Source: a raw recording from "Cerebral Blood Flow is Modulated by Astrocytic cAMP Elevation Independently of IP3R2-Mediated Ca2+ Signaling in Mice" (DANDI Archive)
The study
Astrocytes wrap the brain's blood vessels. The authors ask whether a rise in astrocyte cAMP changes vessel diameter, and whether that needs calcium release through IP3R2. bPAC, a bacterial enzyme that makes cAMP under blue light, is expressed in mouse cortical astrocytes by AAV. Control mice, IP3R2 knockouts, startle and whisker stimulation serve as comparisons.

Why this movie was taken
One of several recordings of bPAC and control mice given a 25 ms blue-light pulse. Male C57BL/6j, about 10 weeks, ketamine-xylazine anaesthesia; somatosensory cortex from above, one-photon macroscope. Albumin-mScarlet labels plasma; astrocytes, cAMP and calcium are not shown. Left: fluorescence. Right: smoothed change from the first 18 s (grey none, white brighter, black dimmer; -5% to +5%). Bright lines along both walls mean widening, dark lines narrowing; one of each means movement. Slow, even brightening of all vessels can come from background bleaching. The pulse is expected at about 19 s, but is not stored or clearly visible. Clip 0-119.2 s, 150 frames 0.8 s apart, each averaging 4 raw frames; an excerpt of a longer recording. Sideways shifts were corrected and broad brightness changes divided out. Scale not recorded; it may be uneventful.

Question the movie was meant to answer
Does the width of any surface vessel change after the expected pulse and, if so, which vessels, in which direction, when and for how long?

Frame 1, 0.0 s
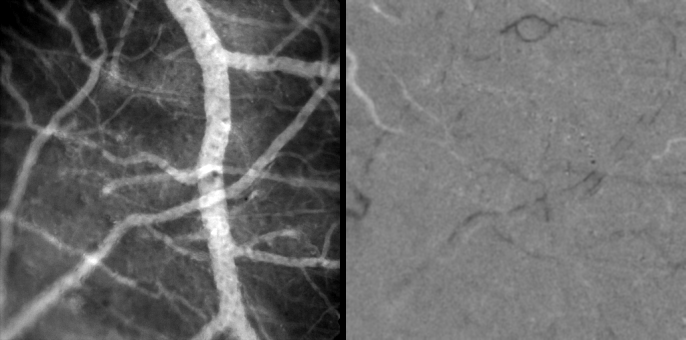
The pial vessels carry blood over the somatosensory cortex, with albumin-mScarlet filling the plasma so that each bright band shows a lumen. The broad, mottled trunk with wide side branches is probably a vein. The narrower, smoother diagonal vessel that crosses it, and the similar one at the left, are probably arteries, judged from shape alone because flow direction isn't visible.

In arteries, smooth muscle sets the diameter: its contraction narrows the lumen and its relaxation widens it. Veins, with little muscle, mostly change passively. Astrocyte endfeet wrap vessels within the cortex and contribute to the glial boundary beneath the pia, from where they could influence this muscle. The recording is listed as coming from a bPAC mouse, so the expected light pulse should raise astrocyte cAMP, although neither the enzyme nor cAMP is visible here.

No pulse is expected yet, so this is spontaneous baseline. The diagonal vessel has dark, partly paired wall lines, as does a stretch of the left one, and both lumens are slightly narrower, by a little under 1%, than their own 18 s average. A thin vessel at the upper left is instead brighter along its lumen, which could mean more plasma in it or a fuller lumen. The trunk's walls show little change along most of its length. Such mixed differences fit spontaneous vasomotion, and any later response must exceed them.

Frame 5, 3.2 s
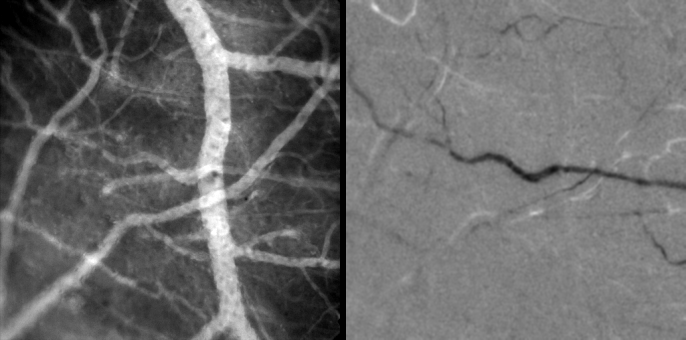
The striking change is in what a thin, winding vessel carries. A stretch of relatively plasma-rich blood enters it at the upper left, spreads along it past the trunk and reaches the far side by 1.6 s. A dimmer stretch then follows the same path in the same order, filling the vessel beyond the trunk by 3.2 s. The whole lumen changes, without paired wall lines, so this is probably a passing swing in haematocrit: red cells exclude the labelled albumin and absorb light. Flow in this vessel therefore runs from upper left toward the right. Finer vessels show similar swings, consistent with uneven red-cell distribution at branch points.

The diagonal presumed artery now has a dark line on one wall and a bright one on the other near the trunk, so it has shifted slightly. Its lumen has also widened, from a little under 1% below its average to a little under 1% above it, and the left artery begins to follow, while the trunk's width holds. Rises this small and this early are probably spontaneous vasomotion. All this precedes the expected pulse, so similar travelling bands or 1% width swings later shouldn't be counted as responses.

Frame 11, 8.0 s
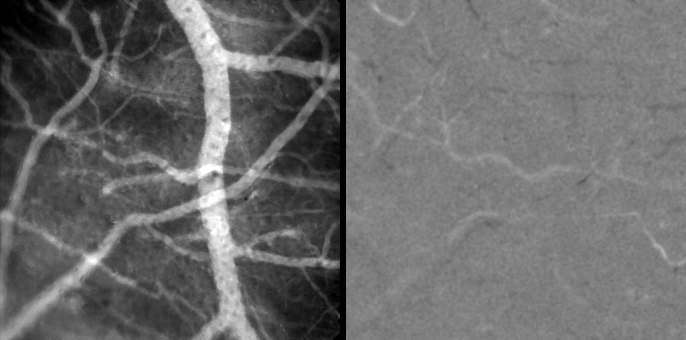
The winding thin vessel is still passing uneven blood. The albumin-poor stretch clears from its upstream end by 4.0 s while remaining beyond the trunk, and a mildly plasma-rich fill replaces it by 4.8 s. A fainter dim swing then runs the same course at 6.4-7.2 s, before brightening returns by 8.0 s. This order supports the left-to-right flow and haematocrit reading. Two limbs join at its upstream end and share some of these swings, so it may be a venule collecting mixed streams, though that is a guess. By contrast, a fine vessel that crosses the trunk higher up and meets the winding one just beyond it has not changed its contents since the start, as expected if its red cells are stalled.

Both presumed arteries widen together, to just under 1% above their average at 4.0-4.8 s, and return to near it by 6.4-7.2 s; the trunk changes by less than half as much. That shared rise and fall is what spontaneous arterial vasomotion, or a common pressure swing, would produce, and it supports calling both arteries. One-sided wall lines on the diagonal artery, clearest at 6.4 s, add a slight movement. The pre-pulse baseline therefore already contains brief width swings of about 1%.

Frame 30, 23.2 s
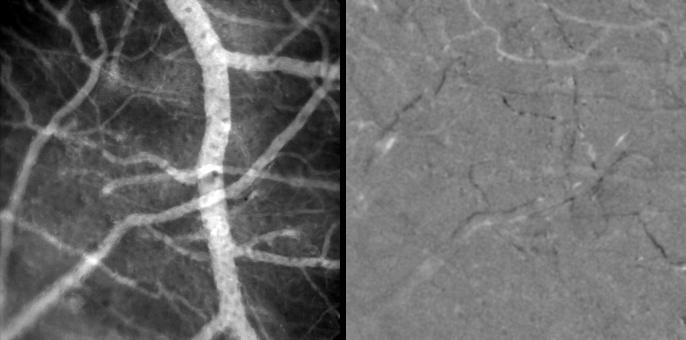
About four seconds after the expected pulse, neither presumed artery has clearly widened or narrowed. The diagonal one has a dark upper wall and bright lower side upstream of its crossing with the trunk (left of it), but the opposite pairing beyond it, suggesting slight local bending. The left artery shows patchy dark and bright stretches, and its lumen is briefly just under 1% narrow, within its pre-pulse range. The trunk has only a faint dark line on one wall.

The clearest event is in a fine vessel: its stalled blood starts to move. Its pattern stays essentially fixed until about 15 s. At 16.0 s red-cell-rich blood darkens its upstream part, by 16.8 s its whole length, and by 17.6 s the dark stretch continues into the winding vessel beyond the junction; by 20.8 s its lower part is plasma-rich. So this tributary drains into the winding vessel, which supports calling that one a collecting venule. Flow resumes about three seconds before the expected pulse, so the pulse is unlikely to have freed it.

The venule itself runs albumin-poor at 8.8-10.4 s, clearly along its whole length at 9.6 s, then plasma-rich by 16.0 s and again at 21.6 s, and fades by 23.2 s.

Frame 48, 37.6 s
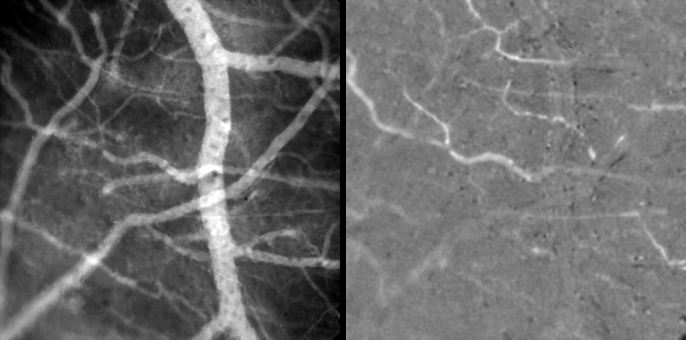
By about 19 s after the expected pulse, no lasting diameter response has appeared. The left presumed artery widens to just over 1% above baseline at 25.6-27.2 s, most in its upper part, and the diagonal one by about half a percent; both are back to baseline by about 30 s. This comes roughly 7 s after the expected pulse, but it is hardly larger than the shared swing seen before it, so spontaneous vasomotion is the simpler reading. The diagonal artery loses most of the opposing wall lines seen at 23.2 s. Brief bright and dark streaks along the left artery's upper part at 28.0-32.8 s add slight movement. The trunk's width still holds.

The winding venule keeps collecting blood of uneven composition. At 25.6 s only its upper feeding limb is plasma-rich, and the vessel below the junction is fainter than that limb, as expected if a second stream dilutes it. One plasma-rich stretch fills it to the far side at 32.8 s, a weaker one follows at 34.4 s and lingers beyond the trunk at 35.2 s, and at 37.6 s another fills both limbs but is faint beyond the trunk. Similar swings preceded the pulse, so they needn't be a response to it.

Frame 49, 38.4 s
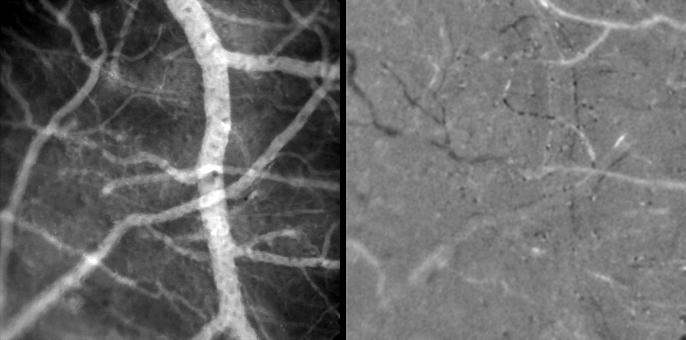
The winding vessel has just pushed its plasma-rich stretch past the trunk and refilled with red-cell-rich blood, a change of content rather than width. Both feeding limbs and the vessel below their junction turn from bright to dark within 0.8 s, while the far segment, faint at 37.6 s, brightens. This again supports left-to-right flow.

A separate fine vessel above it does the same: its upper part darkens while its lower end stays bright, so blood probably runs down it. Another thin vessel at the top right brightens as this happens. Limbs switching together suggest a shared supply or a brief common flow fluctuation, so my emphasis on separate streams mixing unevenly is probably incomplete.

The left artery's upper part has one bright and one dark wall, and the trunk shows a faint opposing pair, both fitting slight movement. The diagonal artery's broad, faint brightening lacks paired wall lines. No diameter response is evident about 19 s after the expected pulse.

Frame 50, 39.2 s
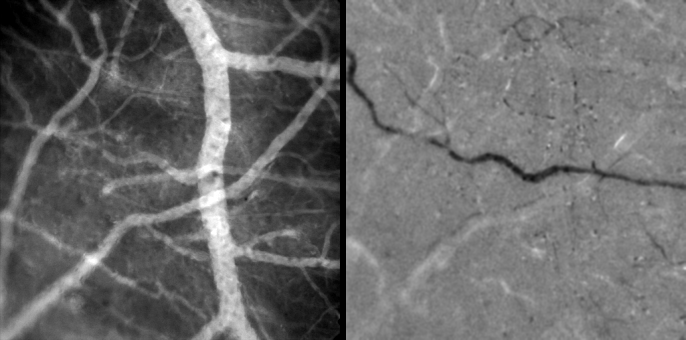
The winding venule now carries a stretch of red-cell-rich, plasma-poor blood along its whole visible length. The darkening confined to its upstream part at 38.4 s now runs unbroken past the trunk to the far edge, replacing the plasma-rich blood there. That fits the left-to-right flow seen before, and the signal fills the lumen without paired wall lines. The lower feeding limb has darkened strongly while the upper one is fading, so the red-cell-rich blood now comes mainly through one limb. This restores some weight to separate, unevenly mixed streams.

The fine tributary loses its plasma-rich lower end, and its short stub at the junction is dark, so red cells probably occupy the confluence. The top-right vessel's brightening has also passed.

The diagonal presumed artery keeps its faint, broad brightening. One stretch beyond the trunk is about 3% wider than baseline at 38.4-39.2 s, but averaged along the artery the gain is only about half a percent, no more than the pre-pulse swings, and the left artery and trunk barely change. About 20 s after the expected pulse this is local tone or movement rather than a general diameter response.

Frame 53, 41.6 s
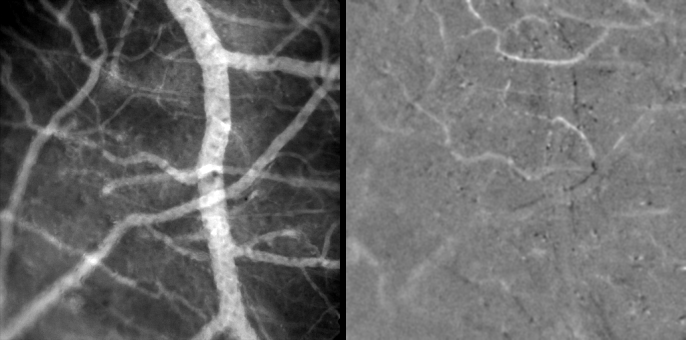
The winding venule clears its red-cell-rich blood and takes in plasma-rich blood from upstream. Its lower feeding limb fades first, at 40.0 s, while the stem beyond the junction stays dark. The upper limb turns plasma-rich at 40.8 s, and that signal fills the stem as far as the trunk by 41.6 s, with the far segment only back near baseline. The upper limb leading the stem strengthens the picture of separate streams converging, with left-to-right flow.

The fine tributary joining just beyond the trunk also becomes plasma-rich, with its junction end still dark, consistent with flow toward the junction. Near the top, a thin curved vessel crossing the trunk brightens from 40.0 s, and the signal extends rightward into its branches, probably a similar plasma-rich stretch.

The diagonal presumed artery loses most of its broad brightening. Its stretch beyond the trunk relaxes from about 3% above baseline at 40.0 s to half that by 41.6 s, and the artery as a whole from under 1% to near baseline, while the left artery also narrows slightly. So a small rise came and went within a few seconds, and about 22 s after the expected pulse there is still no sustained diameter response.

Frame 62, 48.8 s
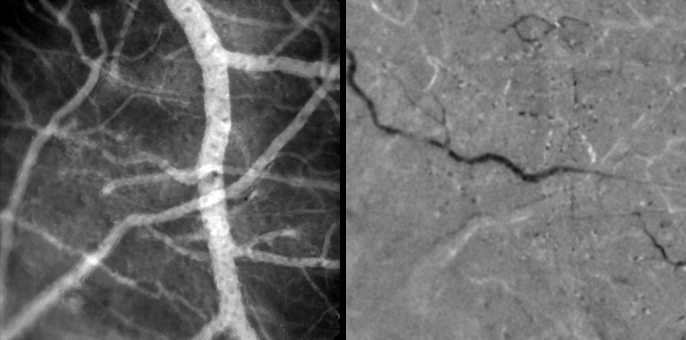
A fine tributary of the winding venule stops moving. From about 44 s its fixed pattern, dark upstream of the trunk and bright near its junction, barely changes through 48.8 s, although it had been switching content within a second or two. That fits a transient stall, in which a red or white cell lodges and holds the column behind it; the movie cannot show which.

The venule keeps flowing and takes in the strongest red-cell-rich stretch yet. It fills with plasma-rich blood out to the far edge by 48.0 s, mostly through the lower limb. By 48.8 s red-cell-rich blood darkens the lower limb and the stem past the trunk, while the upper limb darkens only faintly. Beyond the trunk the darkness tapers to a thin core, perhaps because red cells travel fastest along the centreline, again with left-to-right flow. A fine vessel at the lower right also darkens from 44.8 s, apparently independently.

Both presumed arteries widen a little at 48.0-48.8 s, by about 1% on average, and the trunk does not. The diagonal one has a bright lower wall left of the trunk from 43.2 s, which also suggests slight movement. A rise this small, about 29 s after the expected pulse, matches the spontaneous swings before it.

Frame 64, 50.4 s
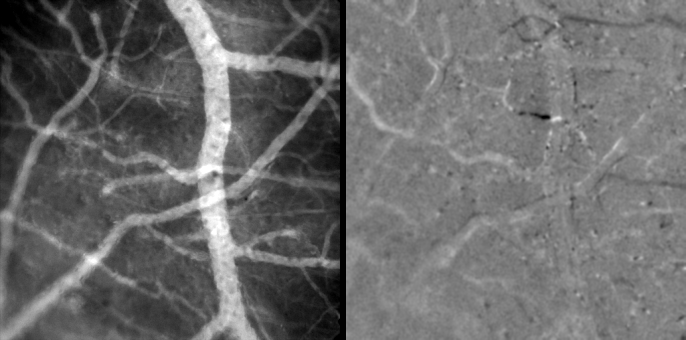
The fine tributary jerks forward once and sticks again. At 49.6 s its contents shift abruptly, leaving a short, very dark stretch just before the trunk and a bright one just past it, and this pair then stays put at 50.4 s. A column that advances and lodges again fits an intermittent capillary stall, with cells packed against a stretch of plasma.

The winding venule, in contrast, flushes its strong red-cell-rich stretch downstream within about 1.6 s. At 49.6 s its upstream lower limb is already clearing while the segment beyond the trunk is dark to the far edge. By 50.4 s plasma-rich blood fills the lower limb and the stem almost to the trunk, leaving only faint darkness ahead. This is the clearest evidence yet for left-to-right flow. The thin looped vessel near the top sends a red-cell-rich stretch rightward across the trunk, apparently independently.

The diagonal presumed artery again has a dark upper and bright lower side left of the trunk, but the reverse beyond it, favouring slight bending. Its mean width, up about 1% at 49.6 s, is back to about half that at 50.4 s, and the left artery likewise subsides. About 31 s after the expected pulse, no sustained diameter response is evident.

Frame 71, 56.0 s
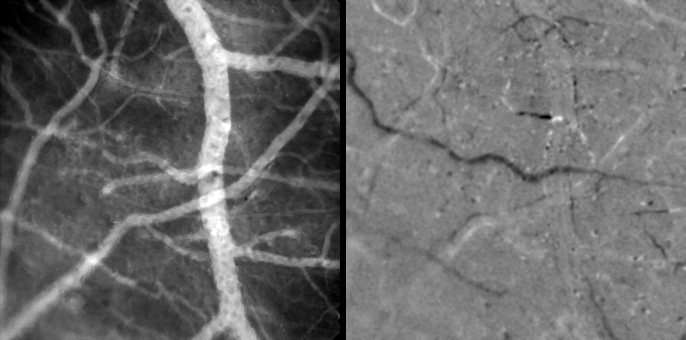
The fine tributary remains stalled: its dark plug before the trunk and the bright plasma stretch beyond it hold almost the same place throughout, creeping slightly toward the junction. Blood in the winding venule it joins keeps moving, so only this branch is held up.

The venule switches between its two feeding limbs as the source of uneven blood. The lower limb sends in weakly red-cell-rich blood at 51.2 s, which reaches beyond the trunk by 52.0 s. The upper limb then fills the stem with plasma-rich blood by 54.4 s while the lower limb shows no matching signal. By 56.0 s the lower limb sends a strong red-cell-rich stretch along the stem past the trunk, while the upper limb is near baseline. Either limb can therefore dominate the stem's content, and its shares probably fluctuate with flow upstream. A thin vessel passing the diagonal artery at lower left also darkens, apparently independently.

The diagonal artery is about 1% wide at 51.2-53.6 s and back to baseline by 56.0 s, when the left one is about 1% narrow; the trunk narrows by no more than about half a percent. Opposing wall signals add slight displacement. About 37 s after the expected pulse these remain small, reversible swings.

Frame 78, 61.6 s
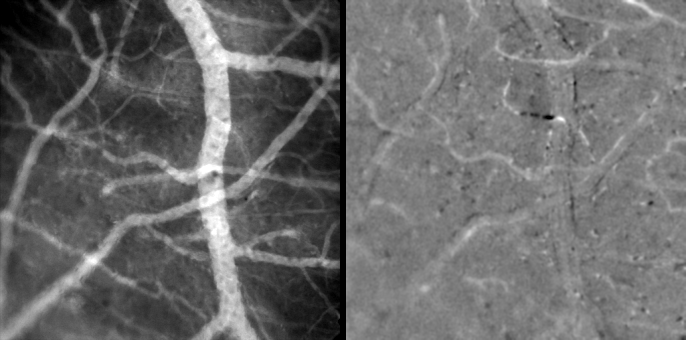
The fine tributary is still stalled at 61.6 s, with its dark plug and bright plasma stretch in place after about 12 s. Together with the slightly earlier hold, broken only by one jerk, its blood has hardly advanced for some 18 s. In awake mouse cortex most capillary stalls last under 8 s [PMC10495839], so this one is long, although anaesthesia may contribute.

The winding venule keeps alternating blood content between its feeders. By 57.6 s plasma-rich blood from the upper limb has filled the stem almost to the trunk, pushing the red-cell-rich stretch beyond it. The lower limb returns red-cell-rich blood by 59.2 s, the upper limb turns plasma-rich at 60.8 s, and by 61.6 s the lower limb does too. The looped vessel near the top sends plasma-rich blood rightward across the trunk between 60.8 and 61.6 s.

The diagonal presumed artery is mildly bright on both sides of the trunk at 61.6 s, but its mean width is only about half a percent above baseline. The left artery's lower stretch brightens, yet that artery is slightly narrow. Brightness without matching width points to bleaching or plasma content, so there is no shared dilation about 42 s after the expected pulse.

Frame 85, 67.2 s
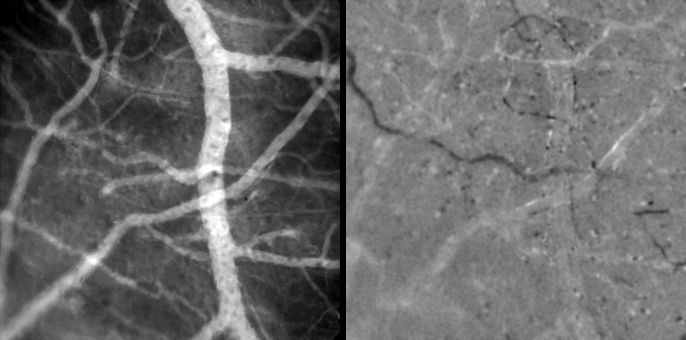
The fine tributary starts to flow again. At 62.4 s the dark plug and bright plasma stretch that had sat at the trunk since about 50 s vanish within one frame; red-cell-rich blood runs down the vessel, reaches the junction by 63.2 s and largely clears by 65.6 s. So the stall was transient, and its release sends stored red cells into the venule. About 43 s have passed since the expected pulse, and nothing ties the release to it.

The winding venule receives first plasma-rich, then red-cell-rich blood, mainly through its lower limb. The 61.6 s brightening clears by 62.4 s. The lower limb brightens by 64.0 s and the stem fills to the far edge by 65.6 s. At 67.2 s red-cell-rich blood darkens that limb and the stem to just past the trunk, while the upper limb stays faintly bright, again showing left-to-right flow.

The presumed arteries are both about 1% wide at 65.6-67.2 s, as the trunk stays slightly below baseline, a swing like those before the pulse. Wall lines on the diagonal one come and go, and faint brightening of the trunk as well makes background bleaching a likely contributor to the fill. No sustained dilation is evident about 48 s after the expected pulse.

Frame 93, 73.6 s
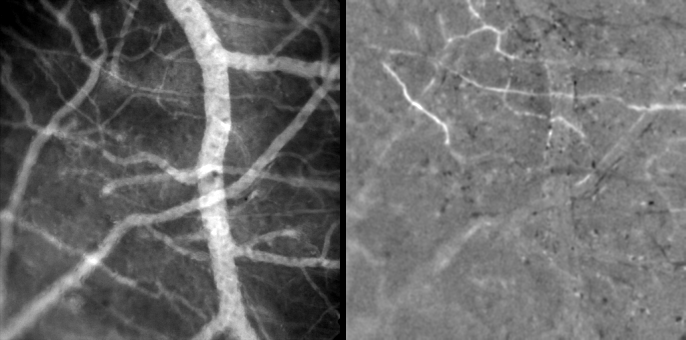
Both presumed arteries widen together and relax again. The left one reaches about 2% above baseline at 71.2-72.0 s, most strongly in its upper part, and the diagonal one about 1%, while the trunk stays at baseline. By 73.6 s the diagonal is back and the left one is falling. A rise shared by the two arteries but not the vein fits spontaneous vasomotion or a passing pressure swing. It comes about 53 s after the expected pulse and lasts only a few seconds, so it isn't a sustained response. The diagonal artery's brighter upper wall beyond the trunk at 69.6-71.2 s, and the dark line along its lower side at 73.6 s, add slight displacement.

The winding venule clears its red-cell-rich stretch and starts receiving plasma-rich blood through its upper limb. The darkness reaches the far edge at 68.0 s and is gone by 69.6 s. A weaker dark stretch fills the stem at 72.8 s; by 73.6 s it remains only around and beyond the trunk, while the upper limb is strongly bright to near its junction.

At 73.6 s the looped top vessel, a thin vessel crossing the trunk and the tributary's upstream part also brighten. Brightening together suggests a shared upstream source or brief flow fluctuation.

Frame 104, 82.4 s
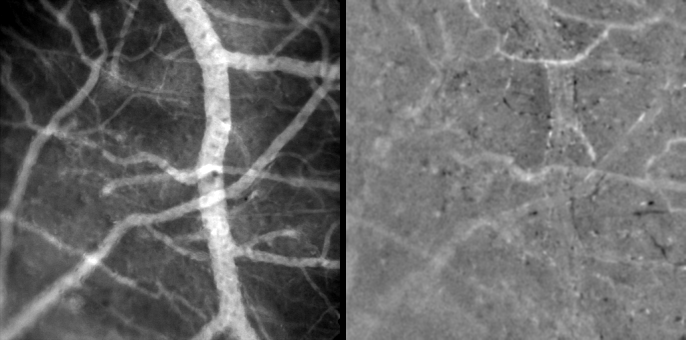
The fine tributary delivers sharply alternating blood to the winding venule, changing what it carries rather than its width. Its plasma-rich stretch, short of the junction at 73.6 s, nearly reaches it by 75.2 s. Red-cell-rich blood darkens the tributary's whole length by 78.4 s and clears from upstream, lingering at the junction at 79.2-80.8 s while new plasma-rich blood enters behind it and nears the junction by 82.4 s. This is strong evidence for flow into the venule.

The venule passes plasma-rich blood to the far edge at 75.2 s and refills by 82.4 s. The looped top vessel also sends two such stretches rightward across the trunk, probably from fluctuating red-cell distribution upstream.

The diagonal artery keeps a faint, broad brightening and a short bright line on its upper wall beyond the trunk, without a lasting partner. The trunk brightens faintly too, with one bright and one dark wall, so background bleaching plus slight displacement explains both more simply than dilation. About 63 s after the expected pulse, no convincing diameter response is evident.

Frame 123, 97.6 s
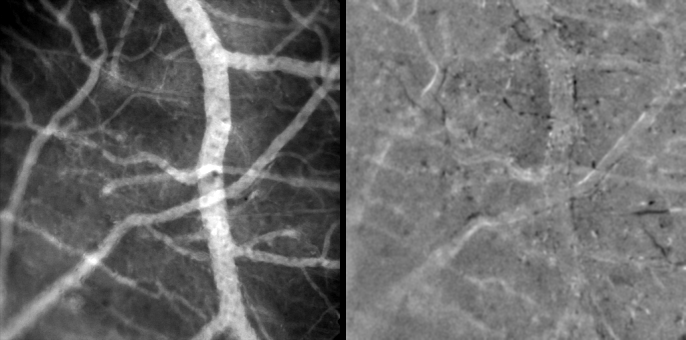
The presumed arteries show another small, shared swing: by 96.8-97.6 s both are a little over 1% wider than baseline, while the trunk is unchanged. That is the size of their earlier swings, so about 79 s after the expected pulse it is weak evidence for a response. Beyond the trunk the diagonal artery's upper wall stays mostly bright and a dark line runs along its lower side near the crossing from 84.8 s onward; at the bend on the other side, the upper edge is dark with brightness beneath. These opposing pairs fit displacement on top of the slight widening, and the faint fill fits bleaching. The left artery's upper branch has one bright wall beside a dark line, also suggesting movement.

Blood content keeps swinging. The fine tributary hardly advances at 88.0-91.2 s, holding plasma-rich blood in its lower part, then red-cell-rich blood sweeps its whole length at 92.8 s; it turns plasma-rich at 95.2 s and darkens again from upstream. The winding venule fills with plasma-rich blood from its lower limb out to the far edge at 91.2 s, again at 94.4-95.2 s, and clears from upstream at 96.0 s while the segment beyond the trunk is still bright, as left-to-right flow predicts. Nearby fine vessels swing too.

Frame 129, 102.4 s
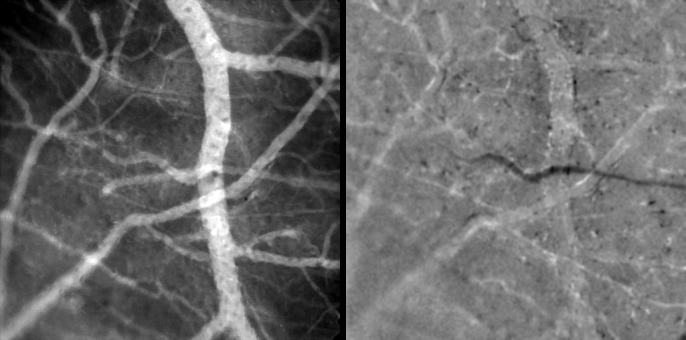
The winding venule carries a plasma-rich stretch and then a strongly red-cell-rich one. At 100.0 s plasma-rich blood fills it from the far left, where it passes the left artery, almost to the trunk. By 100.8 s that stretch has reached the far edge and is clearing upstream. Red-cell-rich blood takes the same path, reaching the trunk at 101.6 s and the far edge by 102.4 s, with the upstream end already cleared. Each stretch crosses in about a second, supporting fast left-to-right flow.

The looped top vessel passes plasma-rich blood rightward across the trunk at 100.0-101.6 s, and the fine tributary brightens at 100.8 s. This near-coincidence suggests a shared fluctuation in red-cell distribution upstream.

Both presumed arteries relax from a little over 1% above baseline to about half a percent by 100.8-102.4 s. The diagonal one's bright upper wall line weakens by 100.8 s and only partly returns near the crossing, in keeping with that small narrowing. Its faint fill remains; about 83 s after the expected pulse, the arterial swings are still brief and reversible.

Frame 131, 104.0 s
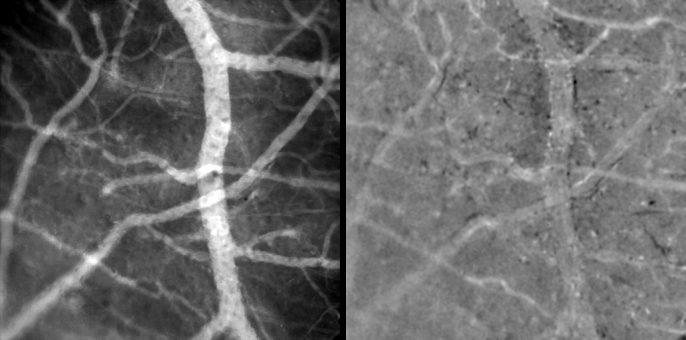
The presumed arteries narrow slightly, and the diagonal one also shifts. By 104.0 s the diagonal is back at baseline and the left one just under 1% below it, from about half a percent above at 102.4 s, continuing their shared swings; the trunk barely changes. The diagonal's bright upper and dark lower wall lines beyond the trunk all but vanish at 103.2 s and return by 104.0 s, and the pair at its bend weakens and partly recovers too. The lines reverse within 0.8 s without a matching reversal in width, so pulsation or breathing probably moves the vessel. About 85 s after the expected pulse, no sustained dilation is evident.

The winding venule flushes its red-cell-rich stretch. Plasma-rich blood reaches the trunk by 103.2 s and the far edge by 104.0 s, again moving left to right. The fine tributary brightens to just short of its junction, then fades. Plasma-rich blood in the looped top vessel extends rightward into its branches by 104.0 s, while a fine vessel at the lower right switches from plasma-rich to red-cell-rich. These are content swings in separate small vessels.

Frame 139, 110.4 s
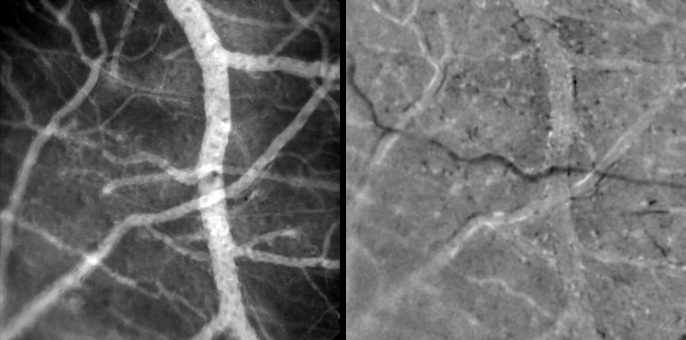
The winding venule takes blood from at least three sources. At 108.0 s plasma-rich blood fills a thin limb entering from the far left and also the upper limb that descends between the left artery and the stem, while the lower limb, the larger one along the left edge, contributes little. The stem brightens almost to the trunk. By 109.6 s that plasma has largely cleared upstream and red-cell-rich blood darkens the lower limb as far as the left artery. By 110.4 s it reaches the far edge, while the thin far-left limb stays faintly bright. This is fast left-to-right delivery from one dominant feeder.

The diagonal presumed artery is about 1% wide at 106.4-107.2 s and 3-4% wide just beyond its trunk crossing, where its bright wall line strengthens. By 109.6-110.4 s bright streaks grow along its lower side at the bend, where the lumen is now about 3% wide. The left artery does not share this: despite brightening, it is about 1% narrow at 109.6-110.4 s. So the diagonal artery's tone probably eases locally, with some displacement, but about 91 s after the expected pulse there is no general arterial dilation.

